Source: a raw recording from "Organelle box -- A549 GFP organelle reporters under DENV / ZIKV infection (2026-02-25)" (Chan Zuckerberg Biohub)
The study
Live A549 human lung adenocarcinoma cells, each well carrying one GFP-tagged organelle marker, were imaged in 3D every 6 h on a spinning-disk confocal in two uninfected wells, a Dengue-virus well and a Zika-virus well. The collection allows organelles and cell shape to be compared with and without infection. Nobody chose this field for what it shows; it may be uneventful.

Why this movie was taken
It is an uninfected control for the GOLGA2 (Golgi apparatus) marker. Left, GFP-GOLGA2, a maximum projection that may not span the whole cell depth, shown with gamma 0.7 and fixed contrast; the brightest parts can saturate. Right, label-free phase, one plane, reconstructed from brightfield. Only a minority of cells on this plate appear to carry the tag. There are 4 frames, at 0, 6, 12 and 18 h after the first frame; 0.352 µm per pixel. Filming began a few hours after virus was added to the infected wells. Cells can move, divide or detach unseen between frames. Bleaching, drift and focus are uncorrected. Fields of one well may overlap and are not independent replicates.

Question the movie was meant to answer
Without virus, what do the Golgi marker's distribution and brightness, and the cells' number, shape and position, look like over 18 h, and do they change?

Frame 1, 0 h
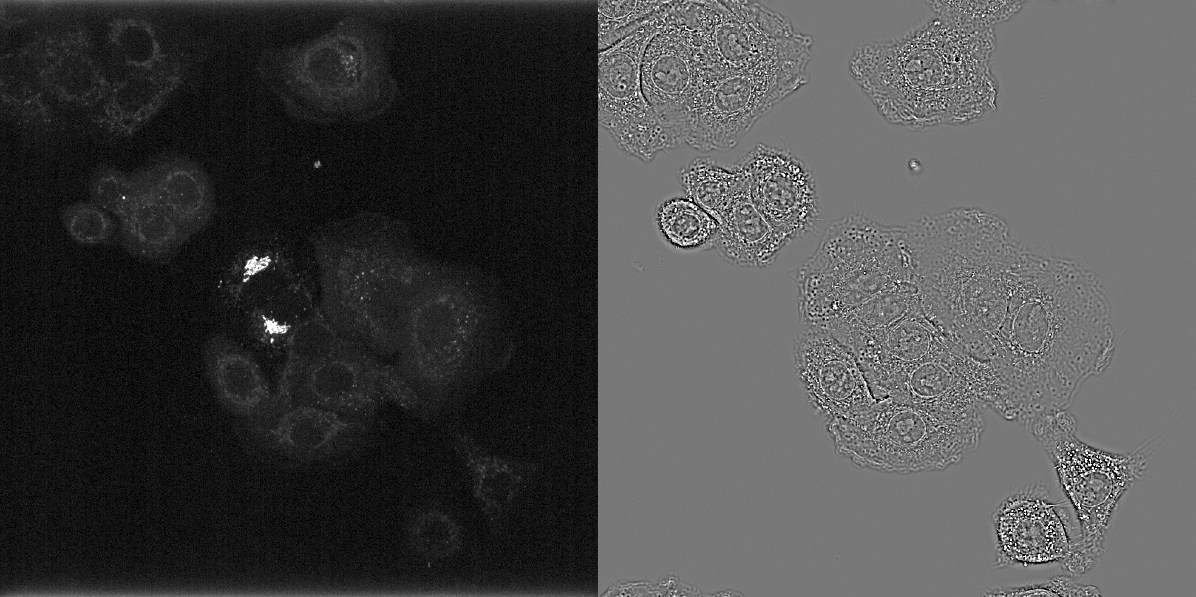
These are A549 lung carcinoma cells, an epithelial line that grows in cohesive islands, and the question is how their Golgi and shape behave over 18 h without virus. GOLGA2 (GM130) is a peripheral protein on the cytoplasmic face of the cis-Golgi. In other work it helps tether vesicles arriving from the ER and supports the linking of stacks into a ribbon, which microtubules and dynein usually gather near the centrosome. The ribbon breaks up at mitosis and reassembles in the daughters, so this control shows how much change ordinary growth brings.

Strong GFP-GOLGA2 is confined to two compact, lobed clusters at the edge of the large island, about 22 µm apart, with a few puncta scattered around them. That fits intact interphase Golgi ribbons in two neighbouring cells, perhaps sisters: two oval nuclei lie side by side with a cell border between them in phase, and each Golgi sits on the far side of its own nucleus. Elsewhere, the weak perinuclear haze and specks are probably autofluorescence or very low expression, so those cells reveal little about their Golgi.

Most cells are spread and flat, with visible nuclei and thin margins, some in islands and some alone. Two are rounded, but each keeps a faint ring around a nucleus-like centre, so rounding alone does not show mitosis.

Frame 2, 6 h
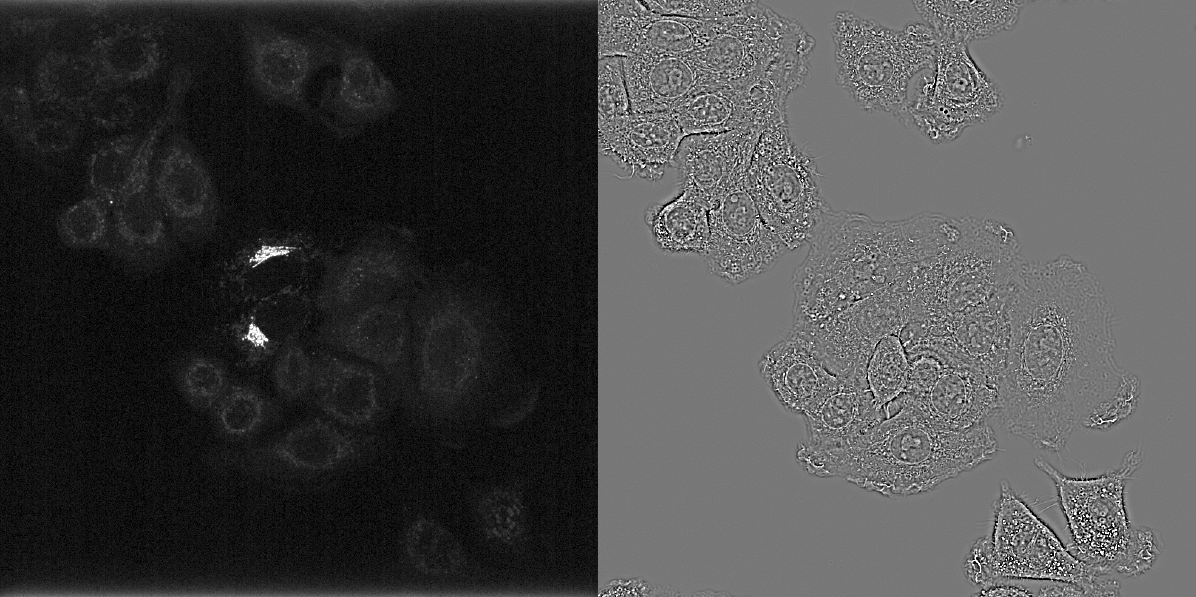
The two GOLGA2-bright cells keep one clustered Golgi each, as interphase cells do, but they reshape it. One Golgi has stretched into strands along its nucleus while the other stays compact, and they now sit about 29 µm apart rather than 22. A thin line of puncta runs between the two nuclei, along the border of the two cells. Ribbons are probably being reshaped as the cells spread and their microtubules rearrange, with no sign of lasting dispersal. Saturation limits any reading of brightness.

The population is probably growing: the cell at the top has been replaced by a pair, and two small nuclei, roughly 11 µm wide, lie where one of about 13 µm sat at the island's edge. Division fits both, but migration could also supply a neighbour. Inside the large island, one untagged cell has contracted into a lens shape with sharp edges and short fibres, beside a domed neighbour. It could be near a division or squeezed by its neighbours. The two rounded cells have apparently flattened without an obvious second daughter, so they were probably spreading rather than dividing; the lower one has a faint line across its nuclear region, from a fold or from two nuclei. The small group has joined the upper island and touches the large one, through spreading and migration, and cells cover about 49% of the field, up from about 41%.

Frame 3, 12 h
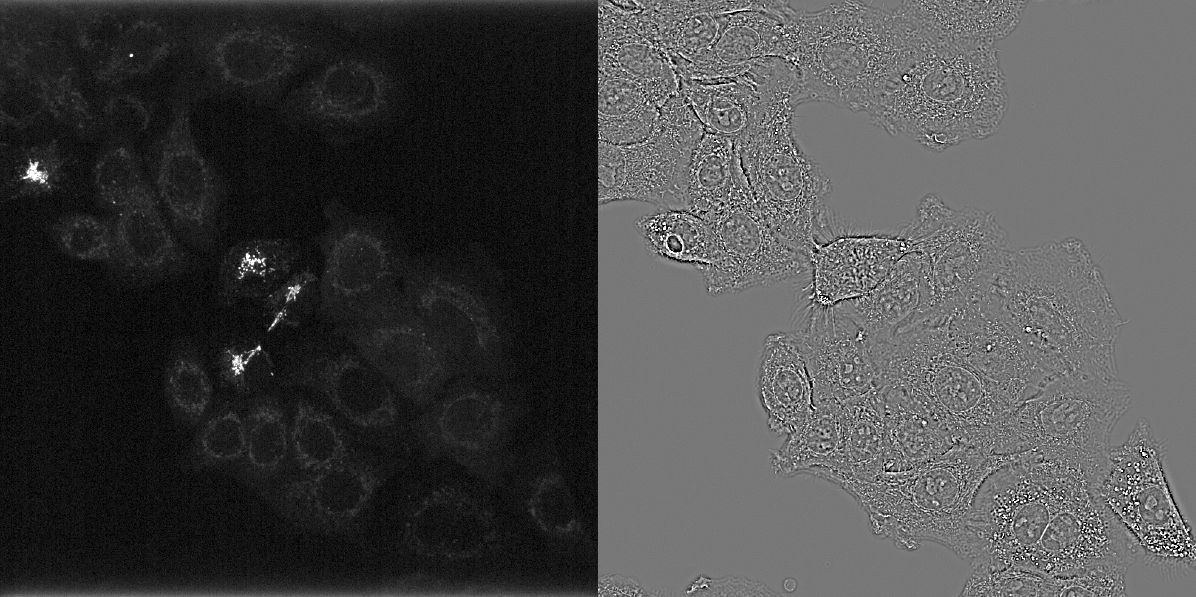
One of the two GOLGA2-bright cells has probably just divided, and the other looks close to doing so. The lower cell's place is now held by two tagged cells whose Golgi reach toward each other: one has a thin arm, the other a second, smaller Golgi piece. The two tips end about 7 µm apart, with a small refractile body between them that looks like a midbody. In other work each daughter first forms two ribbons, a large one by the centrosome and a small one by the midbody, which later fuse (PMC4679863), and this arrangement fits that stage. Arrival of another tagged cell is less likely but possible.

The upper tagged cell has contracted, leaving fine retraction fibres at its margins, and its Golgi is a loose cluster of separate puncta. Phase shows no clear nuclear outline but coarse short rods, which may be condensing chromosomes or surface folds. Unlinking of the ribbon before mitosis is the simplest reading, since stacks separate in G2 (PMC10941482); contraction alone could also rearrange them. The puncta stay clustered, so this is not full mitotic dispersal.

A fourth bright Golgi, at the margin of the upper island close to the field's edge, probably came in with a cell from outside.

The islands keep spreading and merging until nearly all cells form one sheet, about 58% of the field. One lower cell holds two nuclei pressed together inside a shared granular cytoplasm, with the weak perinuclear signal ringing both as one. It is probably binucleate, perhaps after incomplete cytokinesis, although overlapping cells could look similar.

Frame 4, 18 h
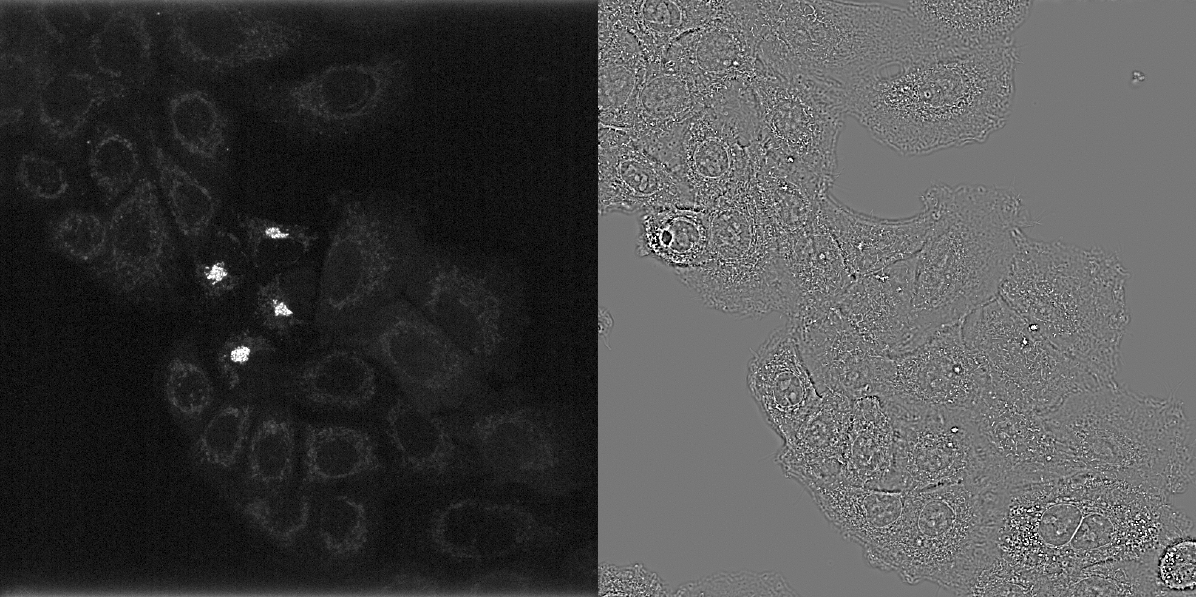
The GOLGA2-bright group now has four separate Golgi, and all are compact, so the broken ribbon, the extended arm and the loose cluster seen at 12 h were passing states. In the cell that had a larger and a smaller Golgi piece there is now one cluster, as expected when the twin ribbons of a new daughter fuse. The contracted cell probably divided: two gathered Golgi lie near its former place, in flat cells that meet at a fresh-looking border, and its fibres are gone. This favours unlinking before mitosis. The four Golgi are also smaller, with bright areas of about 20–30 µm² each against 32–45 µm² for the two at 0 and 6 h, as expected if each daughter received a share. The bright Golgi at the upper island's margin has disappeared, so that cell could instead have joined the group, but it would have had to cross more than 70 µm of crowded cells; it sat beside the field's edge, and leaving is simpler. Microtubules and dynein probably regathered the stacks.

The flattened tagged cells now seal the junction between the upper and large islands, which the contracted cell had narrowed, with a smooth concave edge where they are probably under tension. Cells cover about two thirds of the field. The two touching nuclei persist, which supports a binucleate cell over brief overlap. A rounded cell at the lower corner could be entering mitosis or detaching.

Without virus, then, Golgi form varies from cell to cell and over hours, much of it probably with the cell cycle, but shows no lasting dispersal. Saturation and so few tagged cells leave brightness unresolved.

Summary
In A549 cells, GOLGA2 marks the cis-Golgi. In other work, microtubules and dynein gather its stacks into a ribbon beside the nucleus, and the ribbon unlinks as cells approach mitosis. At 0 h, two compact Golgi clusters shine in two neighbouring cells at the edge of the large island. By 6 h, one has stretched along its nucleus while the other stays compact. At 12 h the group holds three Golgi. Two reach toward each other across a midbody-like body, as in daughters that have just divided; the third is loose puncta inside a contracted cell. By 18 h there are four, all compact and each smaller than the original two. The two tagged cells therefore probably divided one after the other, the lower before 12 h and the upper after it, and the daughters rebuilt their Golgi. Arrival of a tagged cell, such as the one at the upper island's margin at 12 h, is less likely but not excluded. Meanwhile, cells spread, become more numerous and join separate islands, which touch at 6 h and form nearly one sheet by 12 h. Division and migration probably both contribute; no cell was caught in the act of splitting.

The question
The movie answers partly. Without virus, the Golgi stays clustered near nuclei but its form changes between compact, stretched and loosely scattered (0, 6 and 12 h), and all four in the central group are compact at 18 h. No lasting dispersal appears. The number of strongly tagged cells in this group rises from two to probably three and then four, and visible nuclei increase. Cells flatten and the islands merge, with cell cover rising from about 41% of the field to 49%, 58% and about 66%. Brightness remains unresolved because up to about 40% of a Golgi's bright area is saturated, and bleaching and focus are uncorrected. With so few tagged cells in one field and 6 h gaps, this describes normal variation but cannot measure its rate.

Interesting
1. At 12 h two neighbouring Golgi extend toward one refractile, midbody-like body, and one of them has a smaller piece on that side. This fits the twin ribbons of new daughters, which fuse later (PMC4679863), and by 18 h each Golgi is single and compact. The four tagged cells may be one clone. Confidence is moderate. Test by tracking every 10 min with a nuclear marker and a midbody marker.

2. Two closely apposed nuclei lie in what looks like one lower cell at 12 and 18 h. The line separates only the nuclei, while granules and the weak perinuclear signal surround both, which favours one binucleate cell. A faint line crosses the same cell's nuclear region at 6 h, so it may have been binucleate earlier. Failed cytokinesis or fusion could explain it. Confidence is moderate for two nuclei in one cell, low for the cause. Test with a membrane label and DNA stain, or by mixing cells of two labels to detect fusion.

3. A cell at the upper island's lower edge contains a sharply outlined round structure, about 5 µm across, at 12 and 18 h. A separate nucleus with its own outline lies beside it, so it is more likely a large vacuole or an engulfed body than a folded nucleus. Confidence is low. Test with 3D membrane, DNA and LAMP1 labelling.

